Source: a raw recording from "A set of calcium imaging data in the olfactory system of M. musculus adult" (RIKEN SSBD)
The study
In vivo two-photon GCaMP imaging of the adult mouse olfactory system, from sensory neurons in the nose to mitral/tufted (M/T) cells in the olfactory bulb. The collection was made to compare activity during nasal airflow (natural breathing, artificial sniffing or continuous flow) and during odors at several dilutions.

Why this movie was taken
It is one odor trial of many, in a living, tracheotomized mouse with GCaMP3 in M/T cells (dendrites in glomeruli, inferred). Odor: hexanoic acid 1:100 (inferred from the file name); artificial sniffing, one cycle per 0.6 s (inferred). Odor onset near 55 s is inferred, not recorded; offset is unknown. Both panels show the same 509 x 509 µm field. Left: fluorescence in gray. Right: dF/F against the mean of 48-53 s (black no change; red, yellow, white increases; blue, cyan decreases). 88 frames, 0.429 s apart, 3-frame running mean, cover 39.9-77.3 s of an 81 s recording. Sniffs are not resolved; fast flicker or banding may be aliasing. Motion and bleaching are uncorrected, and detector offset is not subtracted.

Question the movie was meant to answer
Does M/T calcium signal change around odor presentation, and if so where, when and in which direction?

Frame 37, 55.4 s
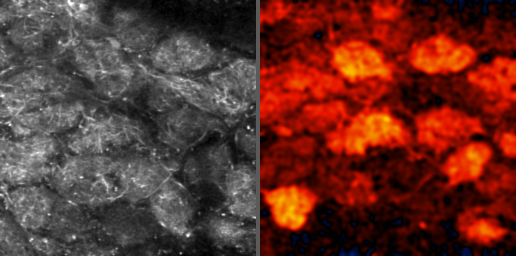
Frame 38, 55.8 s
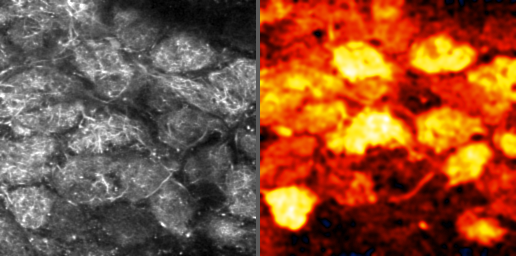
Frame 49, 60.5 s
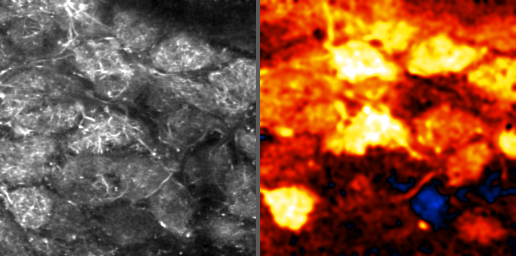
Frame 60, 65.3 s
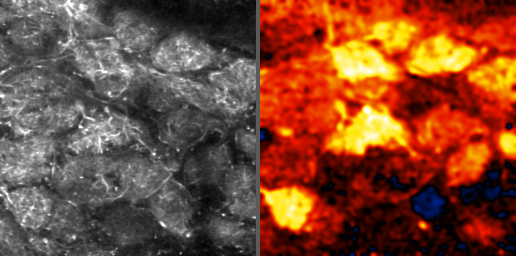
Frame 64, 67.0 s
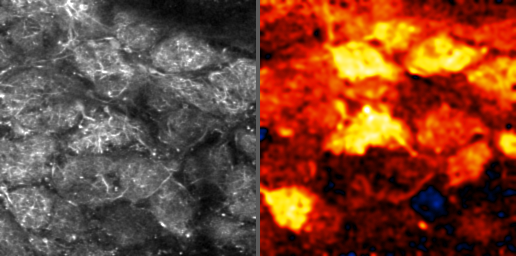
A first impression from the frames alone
Odor excites the tuft while sparing much of the bundle; after odor both light up as one unit. Seen: from 58 to 67 s the adjoining tuft is strongly elevated, but the bundle entering it is an island near baseline. From 68.7 s bundle and tuft form one evenly elevated wedge. Inference: if the fibres are the tuft's own M/T dendrites, odor calcium may be largely confined to the tuft (local synaptic input, dendritic calcium or strong shunting outside it), whereas off-activity spreads along the dendrites, perhaps as spikes. The same cells might then give weak output during odor and stronger output after it. Alternatively, the bundle belongs to another glomerulus or lies across it at a different depth.

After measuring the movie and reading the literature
Bundle and neighboring glomerulus follow different time courses
In a mouse smell center, a bundle of nerve-cell fibres and the glomerulus beside it followed different time courses around an odor in all three trials examined, which fits two neighboring units better than one set of dendrites, but whether they share cells was not tested.

Do the bundle and the tuft it runs into behave as one set of dendrites? The deciding test, tracing fibres through depth, cannot be run on this single plane, so cell identity stays open.

What is seen: in trial 9 the bundle is +14% and the upper tuft +92% in odor; after odor they are +68% and +78%. Drift, repeated frames and saturation are too small to matter. 'Sparing' needs two corrections. The bundle responds at onset in 3 of 3 trials, then declines; and part of its remaining signal in trial 9 may be haze, since its fibre contrast is only +5%.

Repeats narrow the claim. The bundle is below the upper tuft in odor in 3 of 3 trials, but clearly dim in 2. After odor the wedge is even in trial 9, roughly so in trial 8 (72 vs 55%), and not in trial 7 (54 vs 21%). Trial 7 speaks most against shared dendrites: the bundle is active in both phases while the upper tuft goes from +122 to +21%. That is one trial of three.

A comparison added at this check supports two courses: the halves of one region differ by 4-10 points, bundle and upper tuft by 59, and upper tuft and a plainly separate glomerulus by 51. Clustering each trial alone separates bundle from upper tuft in 3 of 3. Separate courses do not prove separate cells.

Several results went against my reading. The lower tuft and junction change sides between trials, so I withdraw the claim that a distinct strand continues the bundle. Border position repeats, but so do control lines, so it is not evidence. Flicker also links the upper tuft to a separate glomerulus. The upper tuft's odor and off patterns match in trial 9 (partial r 0.86), which shared dendrites would predict too. By fibre contrast the upper tuft also rises after odor in trial 9 (+53 to +77%).

Could processing make it? The 3-frame mean smooths and aliases flicker; smoothing and out-of-focus light soften borders and add haze; gamma was inverted and regions were hand-drawn. A single plane can merge structures at different depths. None readily gives opposite changes in neighbors lasting many seconds.

I commit to two separately driven sets of processes at about 65%, and compartments of shared dendrites at about 18%. Inhibition, adaptation and spikes are untested. From file 7 to 9 the bundle's odor signal shrinks and the upper tuft's off-signal grows; trial order is assumed, and three trials in one field cannot establish a trend.

The source paper was not found. The nearest paper opened, PMC8059884, already reports varied courses on M/T dendrites; what is left as new is this one example.

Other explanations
Compartments of shared dendrites (first reader's main idea), about 0.18. For: trial 8-9 pattern, matched fine patterns in trial 9, common flicker after odor, graded lower tuft. Against: in trial 7 the bundle is active in odor (+51%; fibre contrast +56%) and after it (+54%) while the upper tuft falls to +21%. One trial, so not excluded.
Two sister-cell groups in one glomerulus: included in the best explanation (perhaps 0.15 of its 0.65); not separable here.
Bundle crossing at another depth: compatible with the best explanation; untested.
Bundle made of sensory axons: about 0.05; label inferred in the record.
Haze or blur as main cause: about 0.08. It can raise the bundle's odor value and make gradual borders, but does not explain +56% fibre contrast in trial 7 or opposite changes in neighbors.
Motion, bleaching, saturation: about 0.02.
Remainder: other.

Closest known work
Nearest opened: PMC8059884 (passages): glutamate and calcium on M/T dendrites, with glomeruli showing onset-transient, prolonged, adapting and suppressive courses, including to hexanoic acid. Same: neighboring M/T processes with different courses. Left as new: only this example, a dim bundle beside an active tuft, both raised after odor in 2 of 3 trials.
PMC5890244 (passages): sister M/T cells of one glomerulus differ; spikes, no bundle imaging.
PMC3578271 (passages): OFF responses in juxtaglomerular neurons, with stimulus-duration controls; cell bodies, not M/T bundles.
PMC11908152 (passages): excited and suppressed M/T glomeruli by concentration; awake.
PMC3610170 (passages): apparent offset responses from sniff bursts in awake mice; artificial sniffing makes this less likely here.
PMC6175855 (passages): neuropil versus mitral output of one glomerulus; different question.
PMC5329072 (search opening only): spikes travel efficiently in mitral neurites; bears on the compartment rival.

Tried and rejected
Border test: the steepest point falls at about the same pixel in all three trials (within 2 px) on 6 of 6 lines, but on 3 of 6 it is not at the expected border, and 2 of 3 control lines inside bundle and junction also repeat. The constancy is not diagnostic, and I drop the border as evidence.
Flicker: upper tuft also covaries with the separate top glomerulus in odor (0.83, 0.88, 0.64), often more than with the bundle (0.76, 0.39, 0.44). Aliased sniffing and the 3-frame mean can give this, so flicker is dropped as evidence for bundle and lower tuft being one unit.
Factorization: mixed components, one seed, no held-out trial; replaced by per-trial clustering and split-half distances.
Off pattern in upper tuft, trial 7: unlike odor (partial r -0.16) and unlike trial 9 off (-0.20), partly like trial 8 off (0.51). It may be different processes or haze; not resolved.
Off-onset order: half-change 66.5-69.9 s, direction-dependent; no claim.
Drift, duplicates, saturation: small.

